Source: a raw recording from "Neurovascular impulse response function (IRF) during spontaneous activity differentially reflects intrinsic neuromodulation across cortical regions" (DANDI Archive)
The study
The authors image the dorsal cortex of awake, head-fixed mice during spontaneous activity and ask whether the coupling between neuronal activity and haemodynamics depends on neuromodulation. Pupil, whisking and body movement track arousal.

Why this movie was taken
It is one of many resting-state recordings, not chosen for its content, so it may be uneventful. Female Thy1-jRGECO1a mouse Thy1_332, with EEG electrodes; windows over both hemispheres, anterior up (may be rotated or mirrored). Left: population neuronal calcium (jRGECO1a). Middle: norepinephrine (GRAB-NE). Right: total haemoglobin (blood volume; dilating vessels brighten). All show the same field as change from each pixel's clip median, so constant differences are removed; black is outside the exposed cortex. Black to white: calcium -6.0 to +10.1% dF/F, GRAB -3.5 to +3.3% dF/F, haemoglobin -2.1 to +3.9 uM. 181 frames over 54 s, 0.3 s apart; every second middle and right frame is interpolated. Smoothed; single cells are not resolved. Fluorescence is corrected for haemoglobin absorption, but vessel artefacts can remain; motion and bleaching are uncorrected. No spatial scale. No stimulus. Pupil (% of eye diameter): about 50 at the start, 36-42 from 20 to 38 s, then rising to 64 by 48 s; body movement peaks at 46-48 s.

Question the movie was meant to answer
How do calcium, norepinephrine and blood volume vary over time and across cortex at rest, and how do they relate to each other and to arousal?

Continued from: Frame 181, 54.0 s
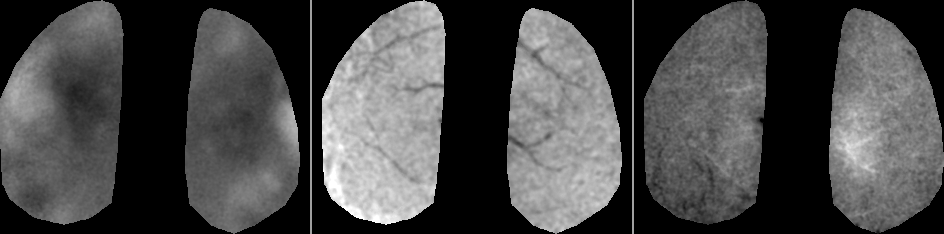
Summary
Awake cortical neurons generate their own activity without a stimulus. Arterioles supply blood to the active tissue, while locus coeruleus axons can alter both through norepinephrine. Until about 38 s, including the small-pupil period from 20 s, neurons alternated between short regional bouts and lulls, often in roughly matching territories of both hemispheres, probably through callosal or thalamic drive; the sharpest was a mirrored lateral flare at 32.1 s. Cortex-wide swings in blood volume hid the vascular answer, but relative to the rest of cortex each active area gained blood about a second later, and arteries visibly filled at 18.6 s. As the pupil widened from 38 s, a broad bout came at 38.7 s, then from 42.3 to about 50 s neurons held a sustained activation over nearly the whole cortex, strongest at 46.2 s as the mouse moved. Winding pial arteries filled within about a second of each major rise; vessels joining the midline were fuller by 50.1 s, probably as veins filled. Neurons then fell into a lull although the pupil stayed at 64%, and resumed lateral bouts at 52.5-53.4 s. GRAB-NE fluctuated throughout, mostly opposite to blood volume.

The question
The movie answers it partly. Calcium varies by area within about a second, and rises broadly with pupil widening and movement, but its fall at 50 s follows the end of movement, not the pupil. Local blood volume follows local calcium with a delay of roughly 0.6-1.5 s at both low and high arousal: about 0.2 uM on average after focal bouts before 36 s, and 0.6-1 uM after the 38.7 and 42.6 s rises. GRAB-NE varies more uniformly. It shows no sustained decline with the small pupil, but climbs by about 3% from 46.8 to 49.2 s, after movement, even where blood volume stays high; this is the best hint of arousal-linked release. It remains only a hint: a mutant sensor that cannot respond to norepinephrine, in another mouse, also swung by more than 1% around movement, and in a second recording of this mouse GRAB-NE fell during arousal as blood volume rose. Whether norepinephrine constricts vessels or changes coupling is unresolved, because one arousal episode changed neuronal activity, movement and pupil together.

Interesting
First, bouts of similar calcium strength drew unequal blood. The 32.1 s lateral flare lasted about 0.3 s and was followed by a local excess of about 0.3 uM, while the anterolateral bout from 35.1 s lasted about a second and was followed by 0.7-1.0 uM. Dilation may integrate activity over time, or lateral vessels may differ. Confidence is moderate to low; optogenetic activation of one area for graded durations would test it.

Second, blood volume stayed raised in one medial territory at 51-54 s despite low calcium and narrowed arteries. Slow capillary or venous drainage is likelier than persistent arterial dilation. Confidence is moderate; two-photon measurement of arteriole and venule diameter and red-cell speed would separate them. Early darkening of midline veins before the arteries filled resembles the early venous haemoglobin fall reported at locomotion onset (PMC11931294).

Third, GRAB-NE fell much more in one hemisphere at 39.6 and 43.2 s, although arteries filled in both. That hemisphere already lost about three times as much signal per uM of haemoglobin before 38 s, and the same asymmetry appears in the second recording of this mouse. Uneven absorption correction or expression is therefore likelier than lopsided locus coeruleus output, with moderate to high confidence. A ligand-insensitive GRAB mutant expressed in the same way should retain the asymmetry if it is optical; adrenergic blockade, or imaging locus coeruleus axons on both sides, would test real release.

